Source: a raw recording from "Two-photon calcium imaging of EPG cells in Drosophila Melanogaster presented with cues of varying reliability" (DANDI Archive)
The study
The authors image EPG neurons, the head-direction (compass) cells of the Drosophila central complex, in head-fixed flies walking on an air-supported ball, with a visual stripe and/or wind as direction cues. They ask how cue reliability shapes the head-direction signal and how cues are combined and learned.

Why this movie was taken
It is one of many recordings, not chosen for its content. Adult female fly 29 (60D05/GCaMP7f) sees a bright stripe in closed loop. Gain is inverted (stripe moves the wrong way when the fly turns) until 19.8 s, ending an 800 s block, then normal. Ball heading, sampled every 1.5 s, is almost constant until about 24 s, rises to 252 degrees at 36 s, returns to 156 by 39 s, then stays near 142-157. Two-photon view of the protocerebral bridge, which runs across the frame; each half maps the full circle of directions. GCaMP7f brightens with calcium. Top: fluorescence, mean of 12 planes. Bottom: rise above each pixel's 20th percentile in the clip, more smoothed; leftover brain movement also shows, and constant signal is subtracted. 183 frames, about 0.33 s apart (three volumes averaged), 0-59.47 s. Motion-corrected in plane, fixed contrast, rotated; may be mirrored. Scale not recorded; the stripe is not shown.

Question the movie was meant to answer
Where along the bridge is EPG activity, and does its position or strength change with the fly's turning or the gain switch?

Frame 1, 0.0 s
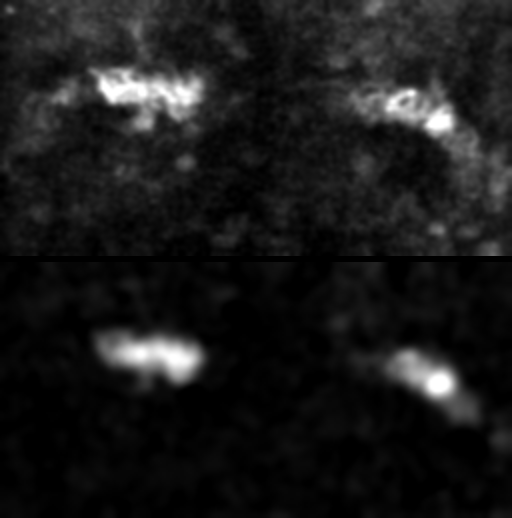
EPG neurons are the fly's compass cells. From other work, their dendrites tile the ellipsoid body ring and their axons end in the glomeruli of the protocerebral bridge, where each half carries a full map of heading. Local excitation and broad inhibition, partly through Delta7 neurons, keep one group of EPGs active as a "bump". PEN neurons push this bump around when the fly turns, while visual ring neurons anchor it to the stripe through plastic inhibitory synapses. Inverted gain sets these against each other: self-motion says one direction, the stripe the other. The experiment probes which one the bump follows, and what happens when normal gain returns at 19.8 s.

Now the compass holds one coherent heading, written twice. GCaMP7f reports high calcium in a block of neighbouring glomeruli in each half, while the rest of the bridge stays dim. One block lies nearer the midline than the other, as expected if the two maps repeat in the same order rather than mirror each other. Both blocks stand out in the baseline-subtracted view, so these EPGs are above their own quiet level, not just densely labelled. With ball heading almost constant, this is probably a bump being held in place; one frame cannot show which cue holds it.

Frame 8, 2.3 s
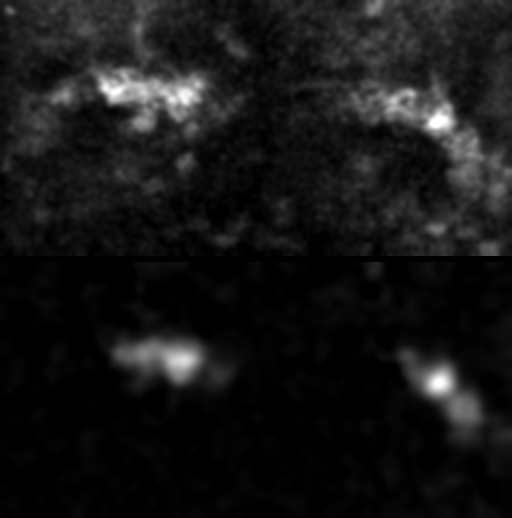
The compass bump is slipping slightly around its ring and weakening. In one half of the bridge, EPG activity fades first in the glomeruli farthest from the midline and a faint signal appears on the midline side. In the other half the midline side fades while the next glomerulus outward brightens. Both copies therefore lean the same way along the bridge, as expected of one heading estimate drifting in two repeated maps. The glomeruli themselves stay in place, so brain movement is an unlikely cause.

The change is gradual and small, with the peaks staying in nearly the same glomeruli. Since ball heading barely changes, this may be slow drift of the attractor, or a small turn or stripe movement that the sparse heading samples miss. The overall dimming, clearest in the first half, probably reflects weaker EPG drive: in other recordings the bump shrinks when flies walk less. Walking speed is not given here, so that remains a guess.

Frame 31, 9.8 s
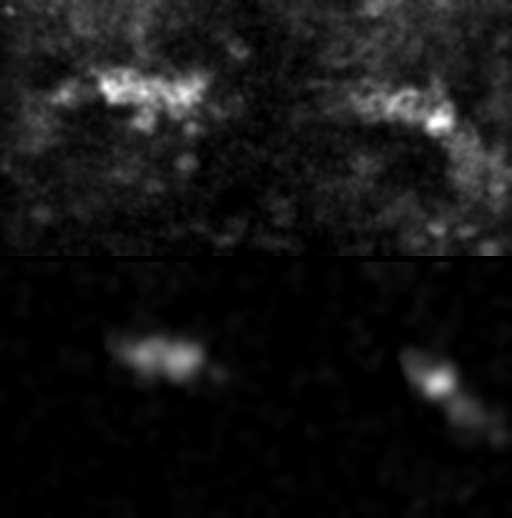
The compass holds nearly the same heading, and its bump stops weakening early in this stretch. EPG calcium keeps falling only until about 5 s, when signal summed over both halves is some 13% below its level at 0 s, and then stays level to 9.8 s. The small lean of 2.3 s mostly reverses: in one half the glomerulus nearest the midline drops until its outer neighbour matches it, and in the other the outer glomerulus fades while the midline-side shoulder persists and the peak stays put. Both copies thus shift back the same way, so the earlier slip was a small wobble around a stable heading, not the start of a steady drift.

The dimming took several seconds, longer than GCaMP7f's usual decay, so it probably reflects EPG activity settling to a resting level; in other flies bump amplitude is higher at higher rotational speed (PMC9729112), and this fly is hardly turning. Recurrent excitation can sustain a bump without turning, and a nearly still stripe could also anchor it. With ball heading almost constant, inverted gain creates little conflict, so this interval cannot show which cue dominates.

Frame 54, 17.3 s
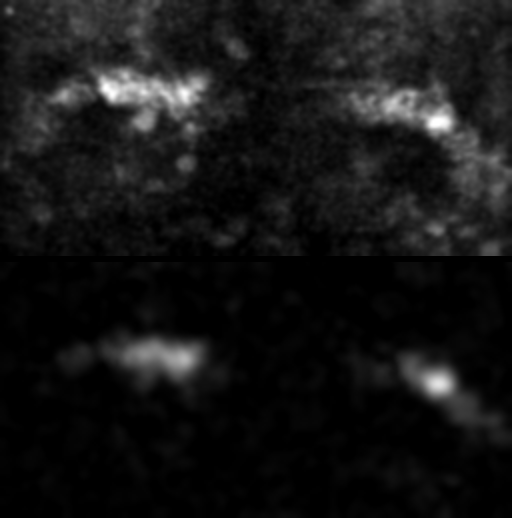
The compass holds its heading: through these 7.5 s, just before the gain switch, the same EPG glomeruli stay active in both halves of the bridge. The earlier weakening has levelled off, with peak calcium about as high as at 9.8 s, so the bump has settled at a lower but steady activity rather than collapsing. A faint flank, on the outer side in one half and the midline side in the other, comes and goes. The matching direction would suit tiny wobbles of one heading estimate, but they are too small to separate from leftover brain movement.

GCaMP7f signal would decay well within this time without continued firing, so the EPGs are being driven throughout, probably by recurrent excitation, perhaps helped by a nearly still stripe. Ball heading is still almost constant, so self-motion and stripe have hardly been in conflict. This gives a stable baseline for the switch at 19.8 s, but does not show which cue dominates.

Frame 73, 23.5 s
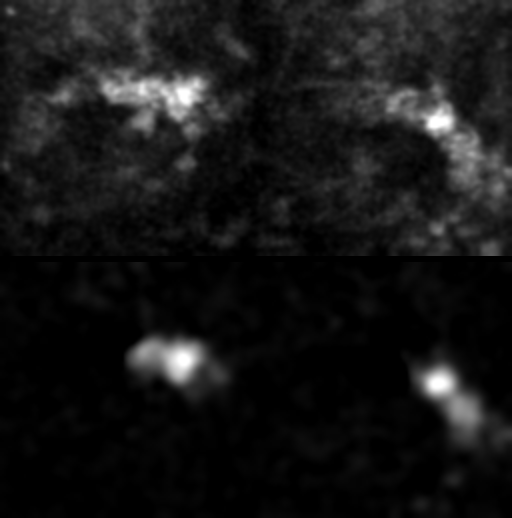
The compass bump strengthens and begins to lean around its ring, but not at the gain switch itself. Across 19.8 s the EPGs keep the same active glomeruli and similar calcium. Only from about 21.6 s does GCaMP7f rise, and from 22.2 s the bump leans. In one half of the bridge the midline-side glomerulus brightens most, while activity on the outer flank falls. In the other half the peak glomerulus brightens in place, its outer neighbour joins it and the midline side fades. Both copies lean by about 20 degrees the same way, as at 2.3 s but with rising activity, so this is one heading estimate moving by about half a glomerulus.

Gain matters only when the fly turns, and the ball moved just 3-4 degrees between 19.5 and 22.5 s, so the switch had little to act on. That small movement coincides with the rise, so the fly is probably starting to walk or shift its legs, which boosts EPG drive. The lean is several times larger than the turn, so PEN input reporting that turn does not easily explain it; stripe input or attractor drift could. A delayed effect of the switch cannot be excluded.

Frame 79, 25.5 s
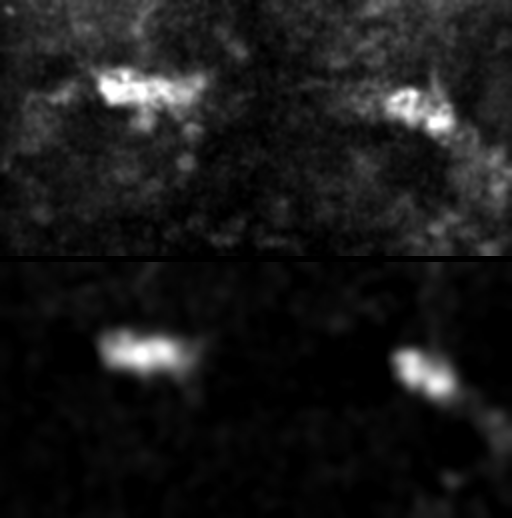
The compass bump now moves decisively, by about one glomerulus in under a second. The EPGs hold the same pattern until 24.8 s. By 25.2 s calcium rises in the next outer glomerulus in one half and on the midline side in the other, while the old flanks are still lit. By 25.5 s those flanks have largely faded. Both copies move the same way along the bridge, opposite to the lean at 23.5 s, so that lean did not begin this movement. The glomeruli stay in place, so neurons are handing activity to neighbours.

One glomerulus is about 45 degrees of heading, and ball heading starts climbing at about this time, so the fly is probably turning. PEN neurons would excite EPGs on the leading side while broad inhibition silences the trailing ones; GCaMP7f decay and volume averaging may add to the brief overlap. With gain now normal, self-motion and stripe should push together, so this step cannot separate them.

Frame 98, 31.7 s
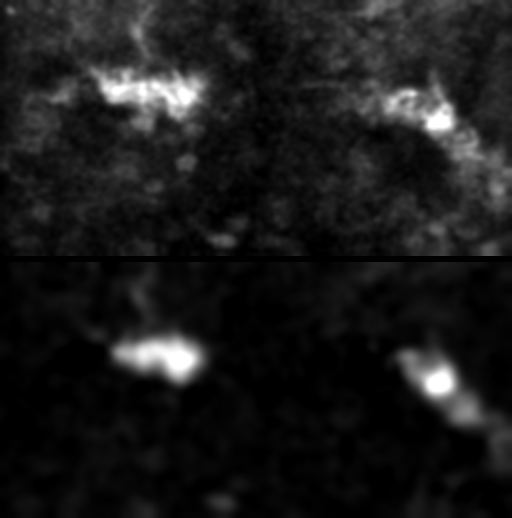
The compass stops following the turn: its bump holds, broadens, then slips back while ball heading climbs. Until about 27.4 s the EPGs largely keep the heading reached at 25.5 s, a step about as large as the 36 degrees the ball turned between 24 and 25.5 s. After that, activity spreads both ways around the ring. In one half the midline-end glomerulus relights beside a block that is still bright. In the other the midline-side flank brightens while the outer peak also gains. By 30.7 s the spread has collapsed backward: GCaMP7f peaks at the midline end in the first half, and in the second the midline-side flank drops while the outer peak and the next glomerulus outward stay lit. Both copies end close to where they sat before the gain switch.

Ball heading rose from 41 degrees at 25.5 s to 122 at 30 s and was 114 at 31.5 s, so roughly 75 degrees of turning left almost no lasting trace. The 8-degree backward turn after 30 s has the right sign for the reversal but is too small to account for it. With normal gain, stripe and PEN drive should agree; the spreading in both directions suits inputs pulling apart, perhaps because the stripe mapping was still shaped by inverted gain. Slow calcium decay could blur a handover, but it would not light new glomeruli on both flanks.

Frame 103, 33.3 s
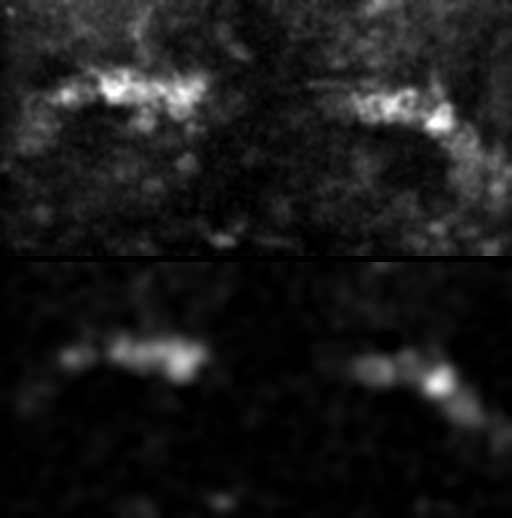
The compass bump flattens and spreads, with new activity on the side opposite its last shift, while its total calcium hardly changes. In the first half, GCaMP7f falls across the block near the midline, while a separate glomerulus farther out appears faintly from about 32.3 s and is clear by 33.3 s. In the other half, the midline side lights up by 32.3 s while the peak stays in place and dims. Both copies gain activity in the direction of the 25.2 s step, so the heading estimate is starting to swing that way, but the handover is incomplete.

The ball turned about 50 degrees between 31.5 and 33 s, so PEN drive is probably recruiting the leading EPGs. The centre of the bump moves by only 10-20 degrees, so it now trails ball heading by well over 90 degrees, and the old EPGs are being held up by something, perhaps recurrent excitation or a stripe mapping altered by inverted gain. Because activity lost from the peak is roughly matched by gain on the flank, this looks like redistribution within the network rather than a loss of EPG drive; volume averaging could also smear a brief movement.

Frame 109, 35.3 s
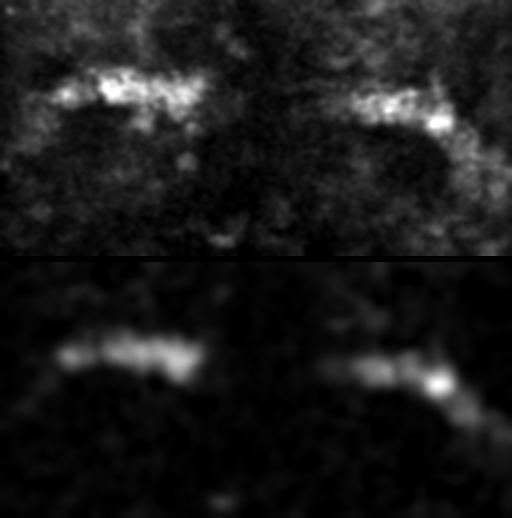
The compass bump wavers, still holding its old heading while new EPGs flicker on ahead of it. From 34.3 s activity partly refocuses: the separate outer glomerulus in one half and the midline-side flank in the other dim, most by 35.0 s, though the first half's flank keeps more calcium than it had at 31.7 s. The peaks stay where they were. By 35.3 s both flanks return within one sample, while the midline end of the first half dims. The 33.3 s spread was therefore neither a completed swing nor fully undone.

The flanks rise and fall together on matching sides of the two maps, which favours shared neural drive over brain movement. PEN drive may be pulling the bump toward new EPGs while stripe input or recurrent excitation holds the old ones, with broad inhibition making the groups compete. Ball heading was already 184 degrees at 34.5 s and still rising, yet the bump is centred within about 25 degrees of its position before the gain switch, so the compass is not following the turn.

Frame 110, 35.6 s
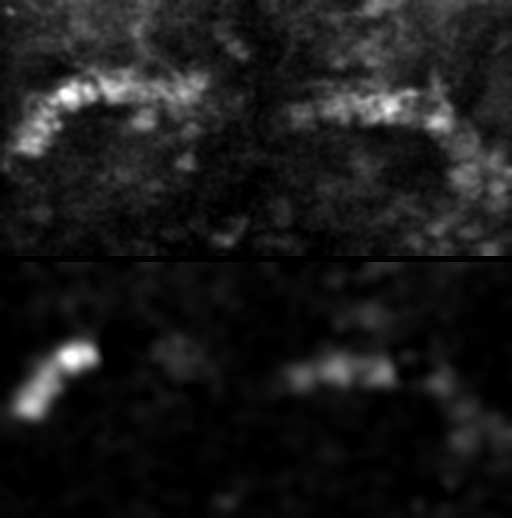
The compass now swings abruptly to a new heading. Within one sample, EPG activity in one half leaves the block near the midline and fills the outermost glomeruli. In the other half the bright outer glomerulus dims and activity extends toward the midline. Both copies move the same way, in the direction of the 25.2 s step but farther, by roughly two or three glomeruli (about 100-140 degrees). The bridge stays in place, so brain movement does not explain it. Old glomeruli keep some raw GCaMP7f signal; subtracting their high baseline makes them look more silent than they are.

The flanks at 35.3 s therefore now look like this swing's leading edge, not just wavering. The ball turned 68 degrees between the samples at 34.5 and 36 s, less than the bump moved in a third of a second, while most of the earlier turning had left the bump behind. The swing is thus best read as a catch-up: a held bump losing a competition to the EPGs that match the fly's real turn. PEN drive from the current turn, the stripe's position, or both could have tipped it, with broad inhibition suppressing the old group. A very fast turn between heading samples remains possible.

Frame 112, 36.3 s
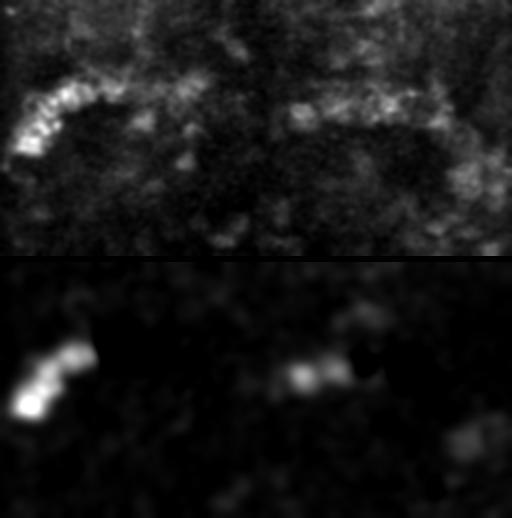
The compass bump keeps travelling the same way and sharpens, so the 35.6 s swing was still under way. In one half, GCaMP7f rises in the outermost glomerulus by 35.9 s and stays high, while the inner end of the active block dims. In the other half, the midline-end glomerulus brightens and becomes the peak above baseline, as activity on its outer side fades step by step. Both copies move by about another half glomerulus, now as a graded handover between neighbours. Activity above baseline grows in the first half but not in the second, so the bump is more focused rather than clearly stronger overall.

The last faint rise at the old heading in the first half is gone by 35.9 s, fitting broad inhibition plus calcium decay. Ball heading reaches 252 degrees at about 36 s, and the bump has now moved most of that way, roughly 150-190 degrees from its start, with the outermost glomeruli hard to judge at the edge of the view. PEN drive during the turn probably powers the last part of the shift; stripe motion could contribute. A weak signal at the outer end of the second half may be the bump wrapping round its circular map, but residual movement is possible.

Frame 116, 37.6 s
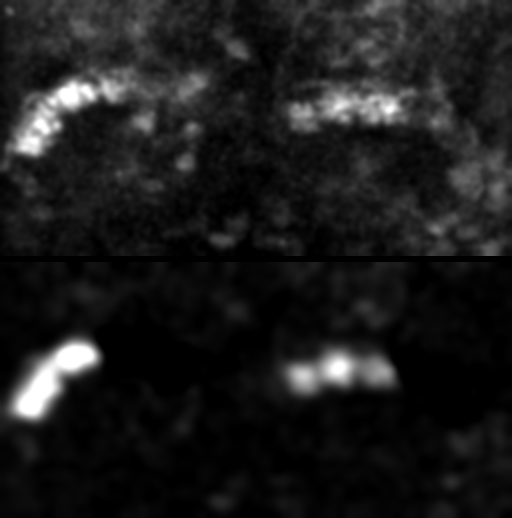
The compass bump pauses at the far point of its swing, then reverses and strengthens. Until 36.9 s the EPGs hold the 36.3 s heading, and the faint signal at the outer end of the second half grows slightly. By 37.3 s that signal fades; by 37.6 s activity has spread abruptly back toward the old heading. In the first half the inner end of the active block brightens strongly, while in the second the peak moves one glomerulus outward and the next one lights up. The outer-end signal fades just as the bump moves away from it, so wrapping round the circular map now looks likelier than residual movement.

Ball heading falls from 252 degrees at 36 s to 156 by 39 s, so the fly is probably turning back, with the opposite set of PEN neurons recruiting EPGs on the new leading side. The trailing glomeruli stay bright, partly because GCaMP7f decays slowly, which widens the bump. The stronger calcium suggests extra drive during the turn. With gain normal, stripe and self-motion should agree, so their roles cannot be separated.

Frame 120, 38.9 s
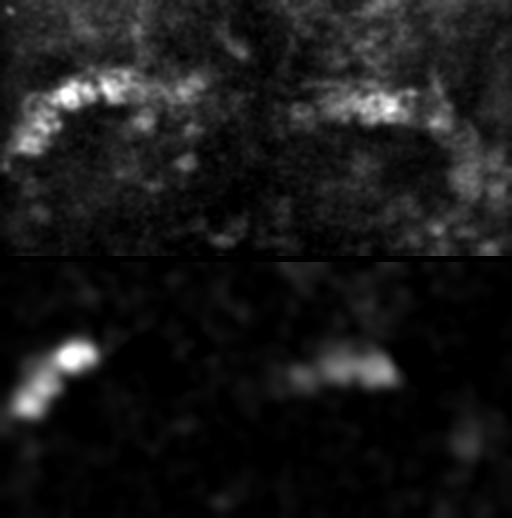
The compass settles toward a new heading as the fly's backward turn ends, now mainly because the trailing EPGs go quiet. GCaMP7f falls steadily in the outermost glomeruli of the first half, leaving the peak at the inner end of the block. In the other half the midline-end glomerulus fades most and the middle one dims, while the outer neighbour holds and matches or slightly exceeds it by 38.6 s. Raw signal also creeps inward in the first half, which the baseline subtraction largely hides.

The abrupt spread at 37.6 s is thus followed by slower sharpening on the trailing side, probably inhibition plus calcium decay. The overall dimming suggests that turn-related drive is fading as ball heading settles at 156 degrees. The fly has therefore not returned to its first heading; it is still about 150 degrees away, and the bump sits some 125-160 degrees from its own starting position. Far from being stranded, the compass has come close to the fly's net turn. It got there unevenly: the ball turned back nearly 100 degrees after 36 s, but the bump moved back only about 20-60.

The faint signal at the outer end of the second half returns by 37.9 s and persists as the bump moves away, so my wrapping explanation at 37.6 s now looks weaker.

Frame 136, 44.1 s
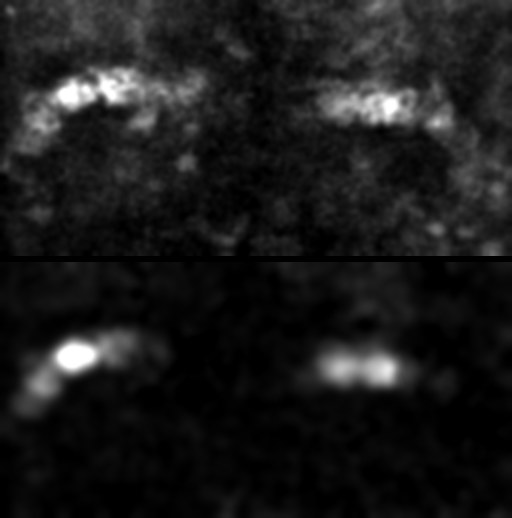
The compass holds its new heading for about four seconds, then leans back with a fresh rise in activity. Apart from a brief relapse toward the trailing side at 39.2-39.5 s, the EPG peaks stay in place until 43.1 s while calcium slowly drains from the outermost glomeruli of the first half and the midline end of the second. By 44.1 s the first half's peak brightens and activity spreads toward the midline. In the other half both main glomeruli brighten, the midline-end one goes quiet and a faint flank appears on the outer side. Both copies thus shift by about half a glomerulus toward the pre-35.6 s heading.

Ball heading stayed at 156-157 degrees through 43.5 s, so a still heading and a still bump agree; recurrent excitation and a nearly still stripe could both hold it. The lean begins as the ball turns back 15 degrees between the 43.5 and 45 s samples, and has the same sign as the earlier backward turn. PEN drive, stripe motion or both probably caused it, and rising calcium suits renewed turning. The slow loss of signal before it suits an EPG network receiving little turning input.

The second half's outer-end signal fades along with the trailing glomeruli, so wrapping is plausible again, though residual movement could contribute.

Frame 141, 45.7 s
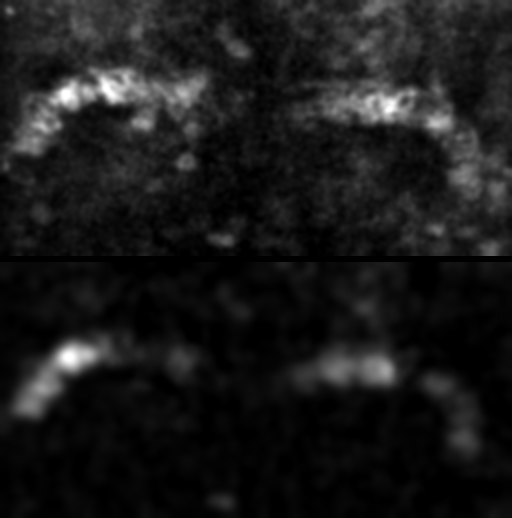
The compass swings briefly toward its old heading and back, then its activity spreads thinly round much of the ring. Until 44.8 s EPG activity reaches further toward the midline in one half and into the next outer glomerulus in the other, with the lean largest at 44.4 s. By 45.1 s these flanks have weakened, while calcium rises in the outermost glomeruli of the first half and at the midline end of the second. The main peaks stay in place.

The lean accompanies a 15-degree backward turn of the ball by 45 s, so at least part of it is probably tracking, with some overshoot: the bump swings back before the ball has moved forward by more than a few degrees.

By 45.4 s weak signals also appear at the first half's midline end and the second half's outer side. These glomeruli include those active before 35.6 s, so the old heading may be faintly reactivated, or inhibition may have loosened enough for a broad bump to wrap around the map. The rises match in the two halves and the tissue does not shift sideways, which favours neural activity, but spots outside the bridge brighten too, so a change of depth or a general rise in activity may contribute. Recurrent excitation meanwhile holds the main peaks.

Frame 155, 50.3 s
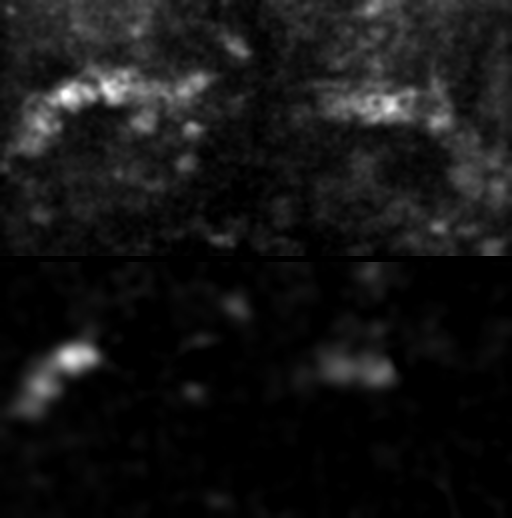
The compass refocuses on its new heading and weakens, as the EPGs flanking the bump fall quiet while the main peaks stay in place. The weak activity at the outer end of the second half and the midline end of the first is strongest around 46.1-46.4 s and mostly gone by 47.7 s. At 48.0-48.4 s both copies lean briefly toward the old heading: activity reaches inward in the first half and shifts outward in the second, while the trailing glomeruli dim. By 49.3 s the lean has reversed, leaving a narrower bump.

Ball heading is 149-150 degrees from 46.5 s, so these excursions are not tracking a recorded turn; they suit an attractor held by recurrent excitation, with inhibition trimming the flanks and perhaps a nearly still stripe anchoring it. Calcium above baseline falls by about a third between 46 and 50 s, as at the start of the recording, which suggests that EPG drive declines when the fly stops turning.

The outer-end signal faded while its supposed partners at the opposite edges stayed bright, which weakens the wrapping idea. An extra dimming of the second half at 50.3 s lasts one sample and is uncertain, because a spot outside the bridge brightens then, so depth movement may contribute.

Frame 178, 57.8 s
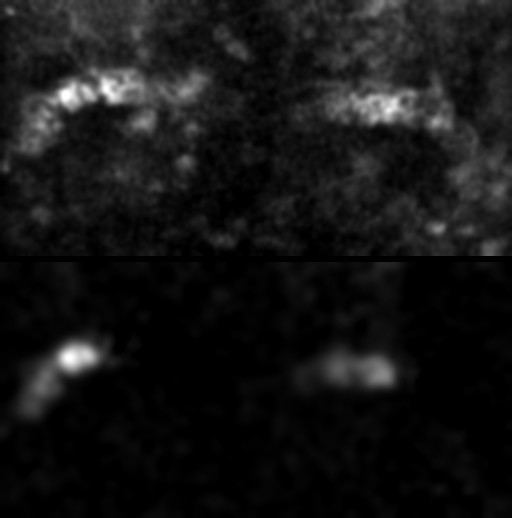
The compass holds its new heading for this 7.5 s, with the same EPG glomeruli active in both halves of the bridge. At 51.0 s both copies lean briefly toward the old heading and fall back by 51.3 s. Activity in the trailing glomeruli, outermost in the first half and at the midline end in the second, sinks by 54.2 s, rises by 55.5 s and partly fades again by 57.8 s. The matching sides suit small wobbles of one heading estimate. The bump is now at its weakest of the whole recording so far, yet steady.

The second half is brighter again by 51.0 s, as the spot outside the bridge fades, so its dimming at 50.3 s was probably mostly movement.

Activity this persistent needs continued EPG firing, probably from recurrent excitation, perhaps anchored by a nearly still stripe. Ball heading is steady at 150-151 degrees from its start, and the bump sits about 90-130 degrees from its own, so the compass still reports roughly the fly's net turn. The shortfall is about one glomerulus, too close to the resolution of this map to call an integration error. With no turning, PEN neurons have little to report and the cues cannot be separated.

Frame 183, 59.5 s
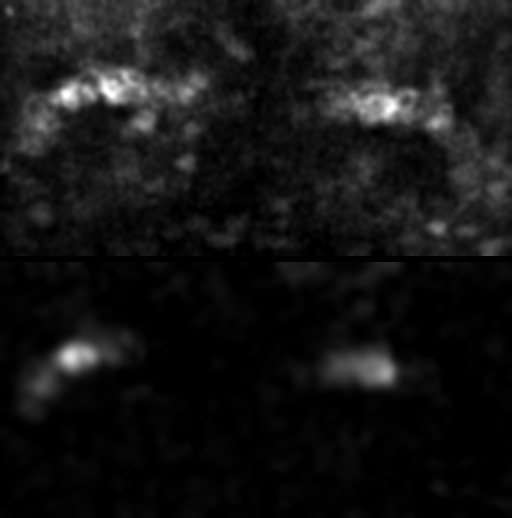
The compass keeps its new heading to the end, with at most a slight lean toward the pre-35.6 s position. The EPG peaks stay in the same glomeruli. From 58.8 s, GCaMP7f signal in the first half weakens in the outermost glomeruli and spreads faintly toward the midline, reaching furthest at 59.5 s. In the second half, the trailing signal at the midline end fades while the outer peak holds. The matching direction suits one heading estimate shifting by less than a glomerulus, but the flank is weak and similar leans at 48.0 and 51.0 s fell back with the ball still, so this is probably another wobble of an attractor held by recurrent excitation.

Across the movie, the EPG bump did not move visibly at the gain switch. It ignored most of the ball's turn between 25.5 and 35.3 s, then caught up in one abrupt swing at 35.6 s. The ball finished about 150 degrees from where it began and the bump about 90-130, in the same sense as the 25.2 s step, so the final position fits the fly's net turn. What failed was the tracking on the way, not the return.

